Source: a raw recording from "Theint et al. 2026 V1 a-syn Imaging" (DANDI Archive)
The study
Lewy body dementias involve alpha-synuclein aggregates in cortical neurons and impaired visual perception. Thy1-jRGECO1a mice were injected in primary visual cortex (V1) with alpha-synuclein pre-formed fibrils, which seed aggregates, or a control solution, then imaged awake through a cranial window over the following months.

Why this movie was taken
It is one of many recordings of spontaneous or grating-evoked activity, not chosen for what it shows. This awake, head-fixed mouse faced a black screen 7 months after injection; fibrils or control is not stated. Two-photon imaging, upper layers of V1, depth not given. jRGECO1a, a red calcium indicator, brightens when neurons and their processes fire; it does not report aggregates. Left: fluorescence. Right: dF/F against each pixel's 30th percentile in this clip, 0% (black) to +61% (white); faint flickering grain is photon noise. Pixels 1.1 µm. 0 to 59.6 s, 150 frames, each averaging four raw frames taken at 10 Hz (0.4 s per frame), so fast events are blurred. The clip is 600 of 3000 raw frames, smoothed and rigidly aligned in plane; motion in depth remains and bleaching is uncorrected. The view may be rotated or mirrored.

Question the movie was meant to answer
How does cortical alpha-synuclein pathology affect spontaneous neuronal activity in V1, compared with control injection?

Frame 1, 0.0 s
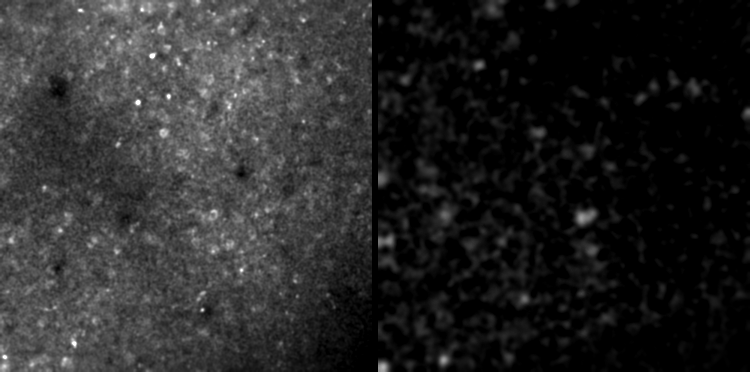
These are excitatory neurons, mostly pyramidal, in the upper layers of mouse V1, embedded in a dense neuropil of dendrites and axons. When a neuron spikes, voltage-gated channels admit calcium and jRGECO1a binds it and brightens. The signal then halves within a few tenths of a second as calcium is cleared (110 to 180 ms in V1 of Thy1-jRGECO1a lines, PMC6181368; 390 ms after viral expression, PMC4846379), so much of a burst can fade within one 0.4 s frame. Even facing a black screen, an awake cortex stays active through recurrent connections, thalamic input and arousal signals that rise and fall with behavioural state. The experiment asks whether seeded alpha-synuclein aggregates, known to form in cortical excitatory neurons, change that ongoing activity; this mouse's treatment is unstated, so the clip alone cannot tell.

At the start the network is quiet and firing is sparse. One neuron near the middle of the field stands out in dF/F and coincides with a ring-shaped soma, as expected for an indicator mostly excluded from the nucleus. A few other somata or processes are weakly raised, while most of the tissue sits near baseline. The faint elevation across one half could be mild neuropil activity. Dark spots are probably blood vessels, which lack indicator. The compact brightest puncta show little dF/F, so they probably mark jRGECO1a stored in lysosomes, a known habit of this indicator (PMC4846379), or lipofuscin, rather than firing.

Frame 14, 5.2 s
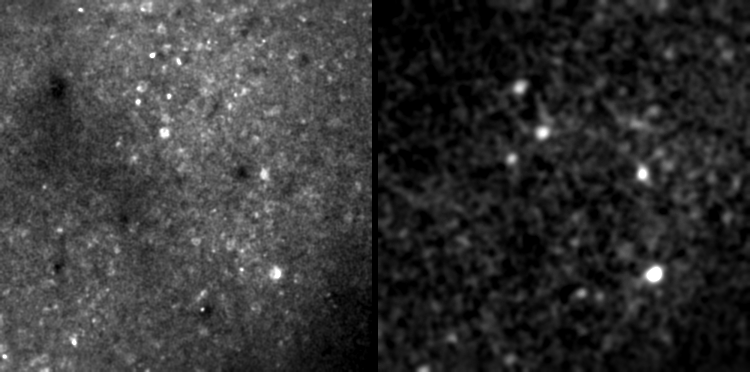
The network moves from scattered firing by single cells to a brief co-activation of a small group. The neuron that stood out at the start falls back to baseline within 0.8 s, as calcium is cleared after a short burst. Over the next few seconds different cells take turns, some strongly. One soma exceeds +50% at 1.2 s. At 3.2 s two others flare together, one at the dF/F ceiling; that one fades by 3.6 s and is strong again at 4.0 s, so it burst twice. Two more, one beside the vessel-like dark spot low in the field, stay raised for at least 0.8 s, which suggests repeated spiking.

By 5.2 s about five well-separated somata, almost all quiet at 4.8 s, have brightened together within one 0.4 s frame, the strongest reaching the dF/F ceiling, probably from bursts rather than single spikes. Most neighbours stay dim, so a depth shift is unlikely to explain it. Shared recurrent input or a change in arousal could recruit such a sparse group, though chance overlap remains possible. A short streak from one soma is probably its dendrite. The faint, widespread rise is probably neuropil activity; a weaker one at 0.8 s came without strong somatic firing.

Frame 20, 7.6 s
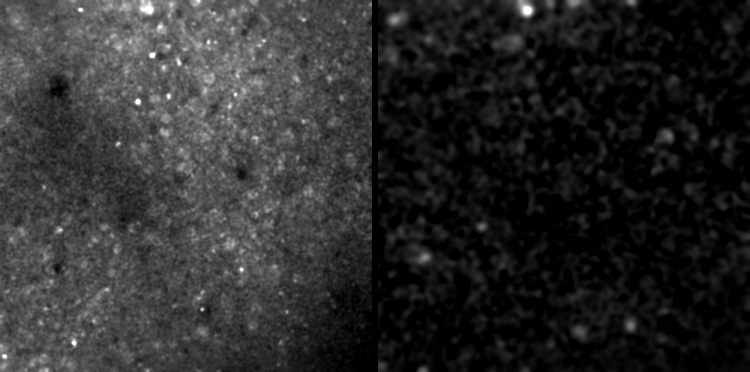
The small co-active group breaks up and firing passes to other neurons, so the 5.2 s event looks like a brief overlap within sparse, shifting activity. Most of its members fade by 5.6 s, but the strongest neuron stays at the dF/F ceiling, is still bright at 6.0 s and is nearly gone by 6.8 s. That suggests several spikes or a long burst, though the capped scale hides when its decay began.

At 6.0 s other somata brighten, one with a faint streak that is probably a dendrite, alongside a diffuse rise across the field. One neuron from the 5.2 s group dims, then brightens again at 6.4 to 6.8 s, which indicates a second burst rather than slow clearance.

By 7.6 s the background is lower and few cells stand out, except one at the field's edge, active since 7.2 s. Shared input to the neuropil has probably waned, but a small depth shift could also lower the background.

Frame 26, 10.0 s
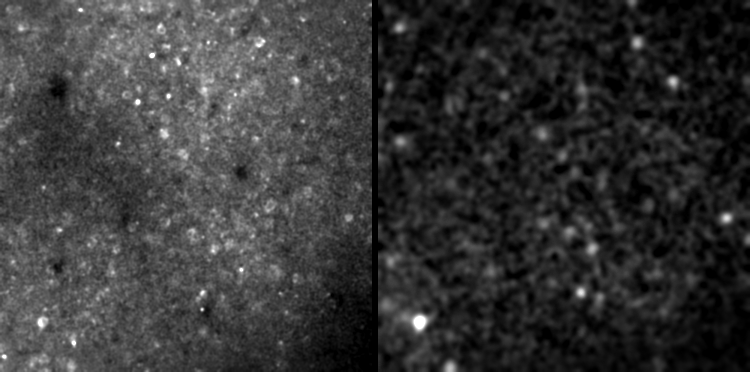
The network fires in a local pair, falls nearly silent, then recruits a scattered group of neurons. One cell, weakly raised at 8.0 s, brightens strongly at 8.4 s, when its close neighbour reaches the dF/F ceiling. The first has largely faded by 8.8 s, while the neighbour stays saturated until then and is nearly gone by 9.2 s. Their staggered timing suggests separate bursts, perhaps started by shared local input. An oblique streak from the first cell is probably a dendrite carrying spike-driven calcium.

Few neurons are active at 9.2 to 9.6 s. Then, within one 0.4 s frame, around ten well-separated somata brighten, the strongest reaching the ceiling. Several are ring-shaped in fluorescence, which supports somatic firing. Diffuse signal rises with them, as at 5.2, 6.0 and 8.4 s, so these rises probably reflect partly shared synaptic drive or an arousal fluctuation, although a depth shift could add to the background and weaker spots.

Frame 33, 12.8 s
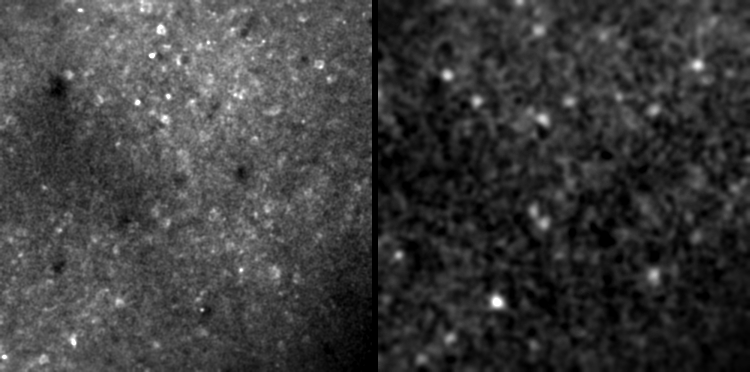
The network lets the 10.0 s group dissolve, then recruits three more scattered groups in turn. Most of that group has faded by 10.4 s, as one neuron elsewhere fires hard, staying at the dF/F ceiling through 10.8 s. By 11.2 s its soma has dimmed to the level of an adjoining streak, probably a dendrite. Thin dendrites usually clear calcium faster than somata, so a streak that outlasts the soma suggests continued local input.

Different cells brighten at 11.2, 12.0 and 12.8 s. The network thins at 12.4 s without falling silent: one neuron near the upper vessel-like spot stays at the ceiling from 12.0 s. Membership is only partly reshuffled: one large ring-shaped neuron is raised at 10.4 s, strong at 12.0 s, fainter at 12.4 s, then up again, which suggests repeated bursts.

The 12.8 s group of around 20 somata comes with a diffuse rise, consistent with shared drive. The neuron at the ceiling falls to about a fifth of its signal within 0.4 s, which is fast but within reach of this indicator. The persistent puncta and vessel-like spots keep their brightness and contrast, so a depth shift is not needed to explain the change.

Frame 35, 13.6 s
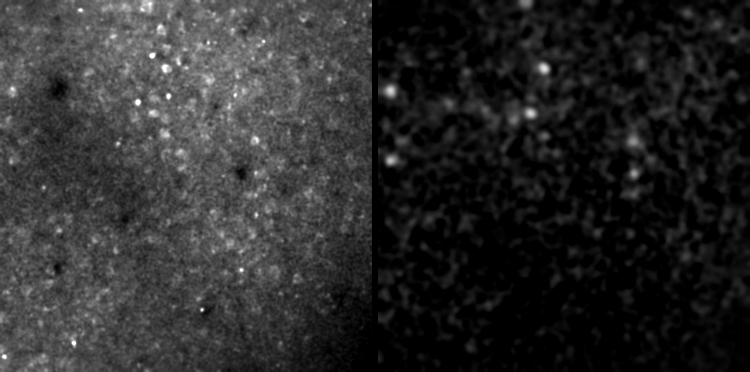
The 12.8 s group dissolves and a smaller set of neurons takes over. By 13.2 s most of the group has faded. The cell that had reached the dF/F ceiling is only weakly raised, while a large ring-shaped neuron stays active and is quiet by 13.6 s, so it fired longer or again. Meanwhile a different neuron brightens at 13.2 s and is still raised at 13.6 s, when its soma is clear in fluorescence.

The diffuse signal outlasts most of the somatic firing at 13.2 s, then drops by about 7% of field fluorescence by 13.6 s, just as other neurons brighten, including one bright soma and two cells near the field's edge. Individual somata and the diffuse signal therefore do not always rise together. Waning neuropil activity is the likelier cause of the drop, because the compact puncta hold their brightness while the tissue around them dims; a depth shift large enough to hide somata should have dimmed those small puncta too.

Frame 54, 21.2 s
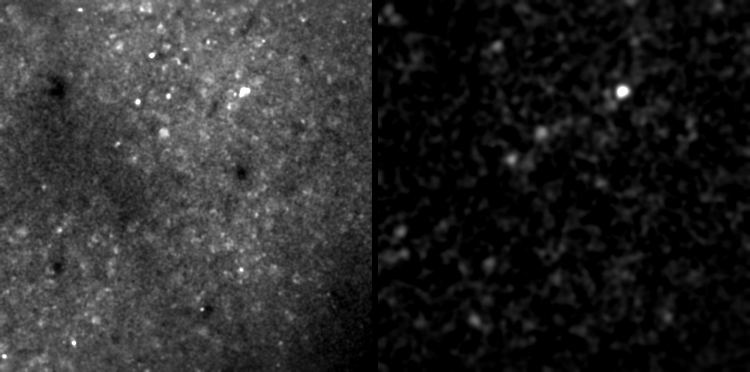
The network fires hard in a few neurons, recruits one more scattered group, collapses briefly, then regains activity in only a few cells. From 14.0 to 14.8 s two neurons in turn hold the dF/F ceiling for two frames each, so both burst repeatedly. At 14.8 s about ten well-separated somata are raised together with a diffuse rise across the field, which again fits shared drive. At 15.6 s field fluorescence is about 6% below the frames on either side and no soma stands out: a network-wide pause lasting one frame. By 16.0 s two ring-shaped somata are active, and at 17.6 s only one weak cell is.

That cell bursts to the ceiling at 18.0 s, then stays weakly raised to varying degrees through 21.2 s; a nearby compact soma is also raised from 18.0 s, on and off. Common local input could drive both. A third neuron brightens at 19.6 s, reaches the ceiling by 20.4 s and is still there at 21.2 s, when its soma is among the brightest objects in fluorescence. Calcium has built up over a sustained or repeated burst, while most neighbours stay quiet.

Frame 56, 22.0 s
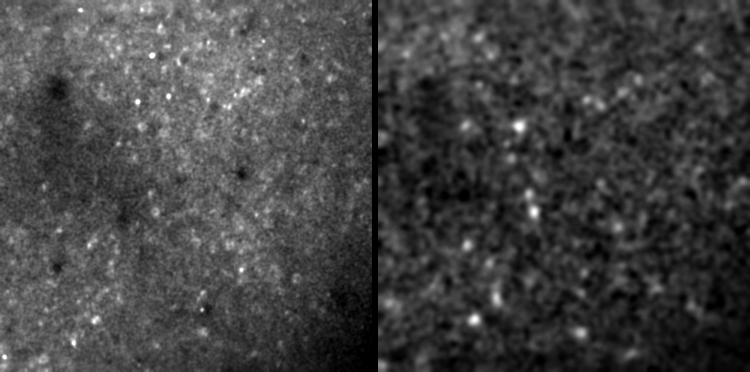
Between 21.2 and 21.6 s the network keeps its sparse pattern. The strongest neuron stays at the dF/F ceiling, and a faint streak beside it is probably its dendrite. One of the two recurrently active neurons brightens while the other dims slightly, so they are not firing in lockstep even if they share some input.

At 22.0 s the network switches to broad co-activation. More than 20 somata rise, about eight of them clearly, including a close pair, and field fluorescence jumps by about 10%. This is a group event with a neuropil rise like the earlier ones, probably shared drive or a surge of arousal. The strongest neuron falls to a bit under half of its signal in 0.4 s, an ordinary clearance for this indicator; in dF/F it seems to vanish only because the surrounding neuropil has brightened. The two recurrently active cells dim as well. Compact puncta and vessel-like shadows stay put at unchanged brightness, so the tissue has not moved far enough in depth to swap one set of somata for another.

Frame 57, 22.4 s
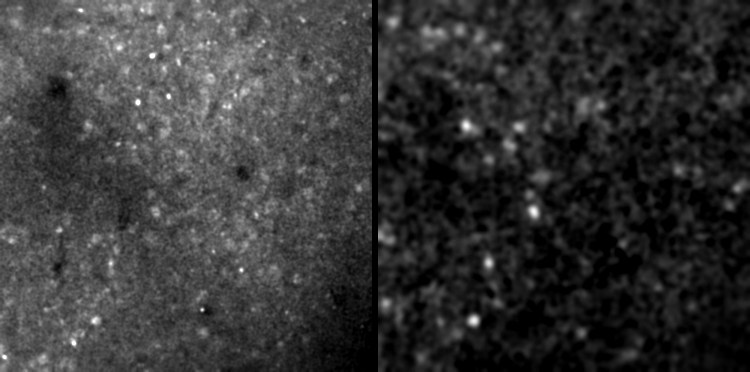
The co-activation changes members within 0.4 s while remaining broad. The diffuse signal falls by about 6% of field fluorescence, yet at least as many somata stand above their surroundings as at 22.0 s, many of them weakly, including a loose cluster near one edge.

The lower cell of the close pair and another soma low in the field hold their signal near the dF/F ceiling in both frames. With an indicator that usually loses about half its signal in 0.4 s, a level that does not fall implies that both kept spiking. The pair's other cell and the neuron above them dim, while a neighbour of the latter brightens, so these cells are firing on different schedules.

Neuropil drive is probably waning first, while local bursts continue. The strongest neuron of 21.6 s keeps fading smoothly, as expected for clearance. Puncta dim by only a few percent, close to noise, so at most a slight depth shift contributes.

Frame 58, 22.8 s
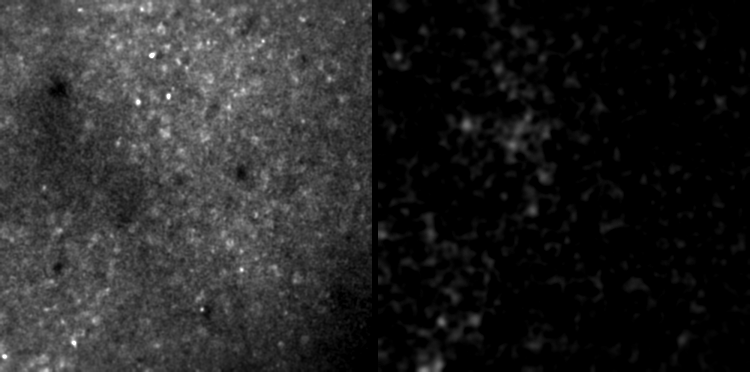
Somatic and diffuse signals collapse together within 0.4 s, leaving only faint activity. The two neurons near the ceiling, the lower cell of the close pair and the soma low in the field, both fall to weak dF/F, as do the neurons above the pair. The loose cluster near the edge is also nearly gone.

Each of the strong somata keeps about 35 to 45% of its signal, the usual one-frame loss when this indicator clears calcium after a burst. Field fluorescence falls by almost 9%, and the fall is shared by neuropil across the field while the small, calcium-insensitive puncta hold to within about 5%. The likeliest reading is therefore that the shared drive ended and both somata and neuropil cleared together, a real lull rather than loss of focus.

Weak, blurred signal persists around a few of the formerly active neurons and in a patch low in the field, where residual calcium or local neuropil activity may remain.

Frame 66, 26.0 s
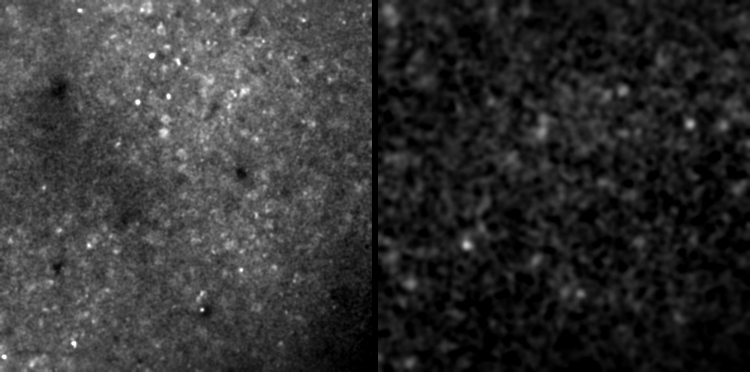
The network regains sparse firing after its collapse, with different neurons taking turns. At 23.2 s almost all the tissue lies at or below baseline. By 24.0 s one neuron near the field's edge, already bright at 23.6 s, reaches the dF/F ceiling, and its round soma stands out in fluorescence. It is dimmer at 24.4 s and nearly gone by 24.8 s, as expected for calcium clearing after a burst.

The diffuse signal rises first low in the field at 24.4 s, then across it by 24.8 s, when some 20 scattered somata brighten, the strongest beside the vessel-like dark spot. One frame later, at 25.2 s, the whole field has lost almost 10% of its fluorescence and only two or three cells stand out; by 25.6 s it has recovered. Such a quick pause and return is too fast for blood flow and leaves the puncta unchanged, so it is probably a brief field-wide silence of neuropil input. The strong cell is weak by 25.6 s, while two others are raised at both 25.6 and 26.0 s, probably from repeated spiking.

Diffuse signal stays up at 26.0 s, consistent with renewed neuropil drive.

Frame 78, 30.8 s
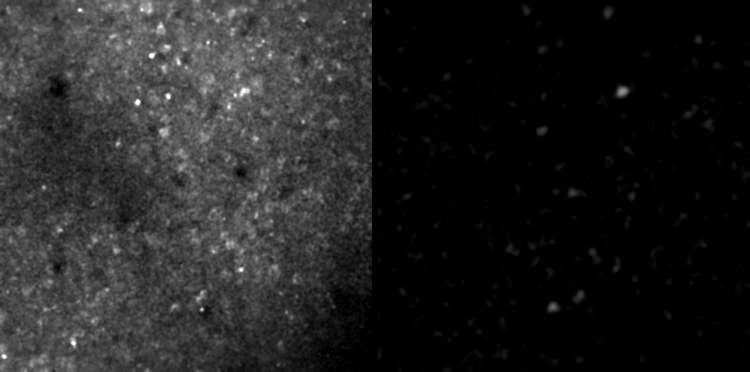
The network builds from two active neurons to a broad, scattered co-activation, then loses most of its signal. By 26.4 s one ring-shaped soma near the central vessel-like spot is at the dF/F ceiling, and by 26.8 s a second nearby is strongly raised. The second has nearly faded by 27.6 s, while the first stays raised and brightens again at 28.4 s with an oblique streak, probably a dendrite, suggesting repeated bursts. More than 20 somata are raised at 27.6 s alongside diffuse signal, and a largely different set at 28.4 s, one near the upper vessel-like spot at the ceiling. At 28.8 s two more are close to it. Prolonged shared drive with changing membership fits this. Puncta dim by about 10% from 27.6 to 28.4 s, near noise, so a slight depth shift may add to the turnover.

The diffuse signal drops by about 8% by 29.2 s, probably as neuropil input wanes. A small cluster near one edge is raised at 30.0 s, but by 30.8 s most tissue is at or below baseline. The strongest neuron of 21.6 s, raised at 26.0 to 26.8 s and quiet at 27.2 to 29.6 s, climbs again from 30.4 s; with landmarks steady, that is renewed firing.

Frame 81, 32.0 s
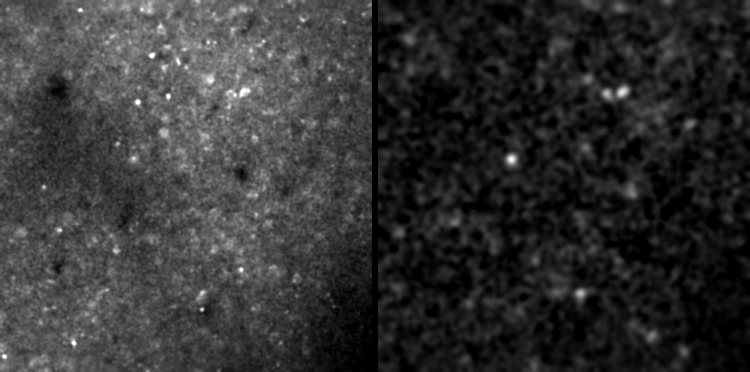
The network resumes sparse firing, with a few neurons bursting on staggered schedules. At 31.2 s two cells already raised at 30.8 s, one in the upper half and one beside the low vessel-like spot, remain active while others fade. By 31.6 s both brighten, the upper one to the dF/F ceiling, and a neuron nearer the middle of the field reaches the ceiling within 0.4 s as its soma appears in fluorescence. The upper cell and the mid-field cell are the same two that were bright together at 21.6 s, so both are recurrent bursters that can be recruited in the same frame. Their local rises far exceed the surrounding change and landmarks are steady, so renewed spiking is the cause.

By 32.0 s the low cell has dimmed a little and the mid-field neuron remains bright. A close neighbour of the upper cell now lights up while that cell fades only slightly, so the pair may share local input but started at different times. Diffuse signal has returned from below baseline, consistent with renewed neuropil drive.

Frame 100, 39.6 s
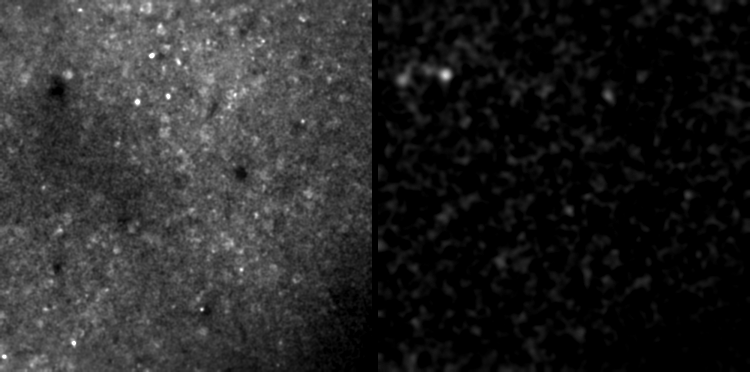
The network thins to one or a few neurons at a time, then fires a short local co-activation. By 33.2 s the neurons active at 32.0 s have returned to near baseline, as expected for calcium clearance, while a different soma toward one edge brightens. That cell is quiet by 34.4 s, when almost nothing stands out, and only isolated or weak cells appear at 36.0 and 37.2 s.

At 38.0 s one neuron near the edge reaches the dF/F ceiling. At 38.4 s the later-starting neighbour of the 32.0 s pair fires strongly, and its ring is clear in fluorescence. Its partner does not join, so any input they share does not always recruit both. At 38.8 s about fifteen somata are raised, nearly all in the upper half, and a soma beside the upper vessel-like spot, weakly raised at 38.4 s, jumps to the ceiling. It holds there through 39.2 s and has begun to dim by 39.6 s, when it is still the brightest cell in a nearly quiet field, with another soma nearby weakly raised.

Diffuse signal is low by 39.6 s, probably from waning neuropil input; bleaching, under 2% over the clip, is too slow.

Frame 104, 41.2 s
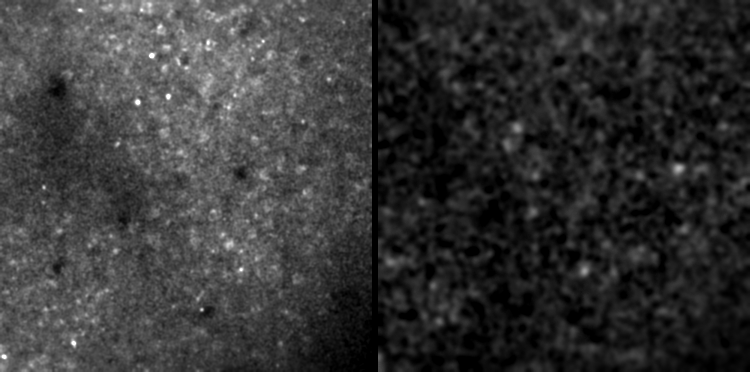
The network passes through a short lull, a brief co-activation and a change of active cells. Both neurons near the upper vessel-like spot are almost gone by 40.0 s. The brighter one keeps about a quarter of its signal from 39.6 s, an ordinary loss as this indicator clears calcium.

At 40.4 s about eight somata brighten within one frame, mostly in the upper half. One of the strongest has a streak running from it, probably a dendrite carrying spike-driven calcium, and two close neighbours light up together. Shared local input could recruit such a group. By 40.8 s most have dimmed or gone while the cell with the streak is still moderately raised, consistent with clearance after a short burst.

At 41.2 s a largely different few cells are raised, the brightest toward one edge, and diffuse signal returns across the field without widespread strong somatic firing. Neuropil driven by incoming axons or by dendritic input that stays below spike threshold could explain this; puncta stay steady, so a depth shift is not indicated.

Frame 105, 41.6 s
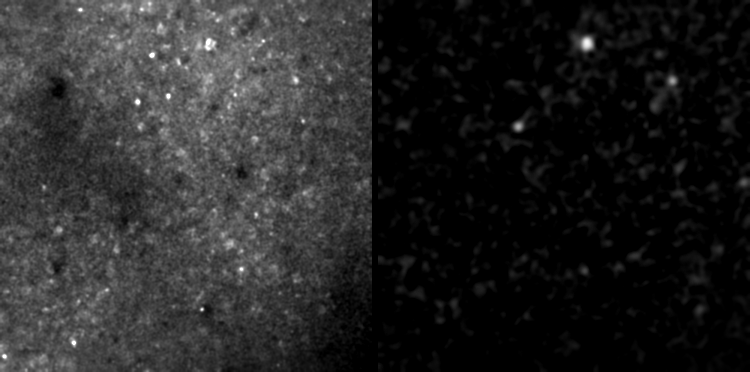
Firing narrows to three well-separated neurons as the diffuse signal collapses by about 8% of field fluorescence. The strongest, near the top of the field, jumps from weak signal to close to the dF/F ceiling within 0.4 s. Its soma was already faintly visible in fluorescence and is now much brighter, so it has fired a burst. A second soma, toward one edge, also brightens, with a weaker patch beside it that could be a dendrite or a neighbouring cell. The third was already raised at 41.2 s and now shows a short oblique streak, probably its dendrite; its close neighbour has faded, so the two are not firing in lockstep.

The brightest cell of 41.2 s keeps about half of its own signal, an ordinary one-frame clearance; in dF/F it looks almost gone because the neuropil around it has dimmed as well. As at 13.6 s, somatic bursts and diffuse signal part ways, so a few neurons can burst while field-wide neuropil drive is waning. The small puncta hold their brightness, which argues against a change of focus.

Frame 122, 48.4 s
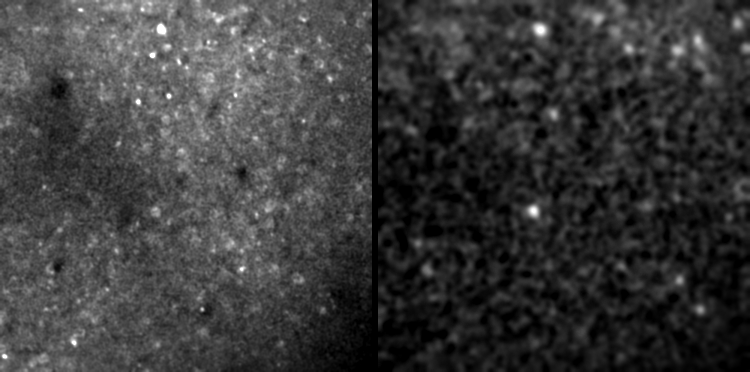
The network drifts through sparse but strong bursts to near-quiet, then co-activates a scattered group. The three neurons of 41.6 s have faded by 42.8 s. Two ring-shaped neurons near the top take over in turn: one is strong at 42.0 to 42.4 s, the other near the dF/F ceiling at 42.4 to 42.8 s. The second is almost quiet by 43.2 to 43.6 s and raised again at 44.0 s, so it fired a second, weaker burst. At 43.6 s the soma beside the upper vessel-like spot, last bright at 39.6 s, flares to the ceiling alone and is nearly gone 0.4 s later.

By 44.8 s few cells stand out. One soma is weakly raised then and at 46.0 s, suggesting low-rate spiking, while another low in the field reaches the ceiling at 45.6 s and is fading at 46.0 s. Both are near baseline by 47.2 s.

At 48.4 s around 20 somata rise in one frame. Two, one near the top and one near mid-field, are near the ceiling and clear in fluorescence, probably from bursts. Weaker cells cluster along the upper edge, where the field-wide diffuse rise is strongest. Shared drive to the neuropil fits this, as puncta do not dim.

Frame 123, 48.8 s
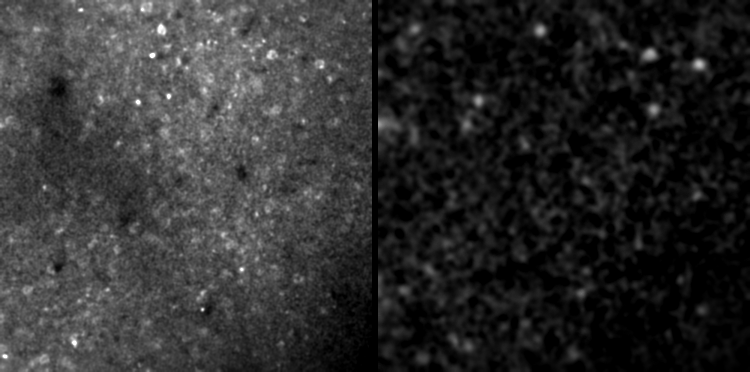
The active set turns over within 0.4 s as the diffuse signal collapses. The mid-field neuron that was near the dF/F ceiling keeps about a fifth of its signal. That is fast, but within reach of an indicator whose signal can halve in under 0.2 s in this kind of mouse (PMC6181368), and it fits a single short burst. The strong neuron near the top only dims, so it probably fired longer or again.

The weaker cells along the upper edge fade, and different neurons nearby become moderately raised. Two of these show clear rings in fluorescence; they are the same two neurons that burst at 42.0 to 42.8 s, so renewed spiking is the likelier cause of their rise. A few weaker cells also appear on the opposite side of the field.

Persistent puncta and vessel-like spots keep their place and brightness across the change. The somata are several times larger than these puncta, so a depth shift big enough to remove one should have removed puncta too. Waning shared drive, with a staggered second set of neurons still firing, explains the frame better.

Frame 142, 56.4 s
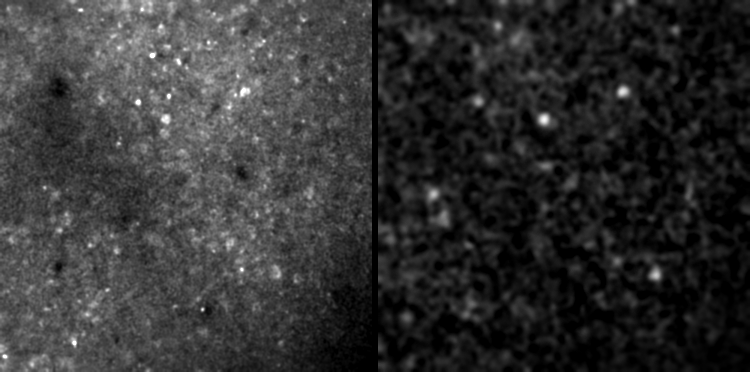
The network thins to near-quiet with isolated bursts, then recruits another scattered group. At 49.6 s, with diffuse signal low, the soma beside the upper vessel-like spot flares to the dF/F ceiling again, as at 38.8 and 43.6 s, so its bursts do not need a field-wide rise. It is fading at 50.0 s and quiet by 51.2 s, when a compact bright object low in the field flares and looks larger; it is probably an active soma rather than inert lipofuscin.

At 53.2 s one ring-shaped neuron bursts strongly above a modest diffuse rise. Then at 53.6 s field fluorescence falls by about 10%, the largest drop so far, and no soma stands out. Puncta do not change, so this is probably a pause in neuropil and somatic activity together. At 55.2 s one soma beside the central vessel-like spot brightens.

At 56.0 s the neuron that dominated 20.4 to 21.6 s is at the ceiling once more. By 56.4 s about six neurons are clearly raised: this one, now fading slightly, a second near the ceiling, and weaker cells, one of them also raised at 48.8 s. Diffuse signal has spread to the upper field, consistent with shared drive.

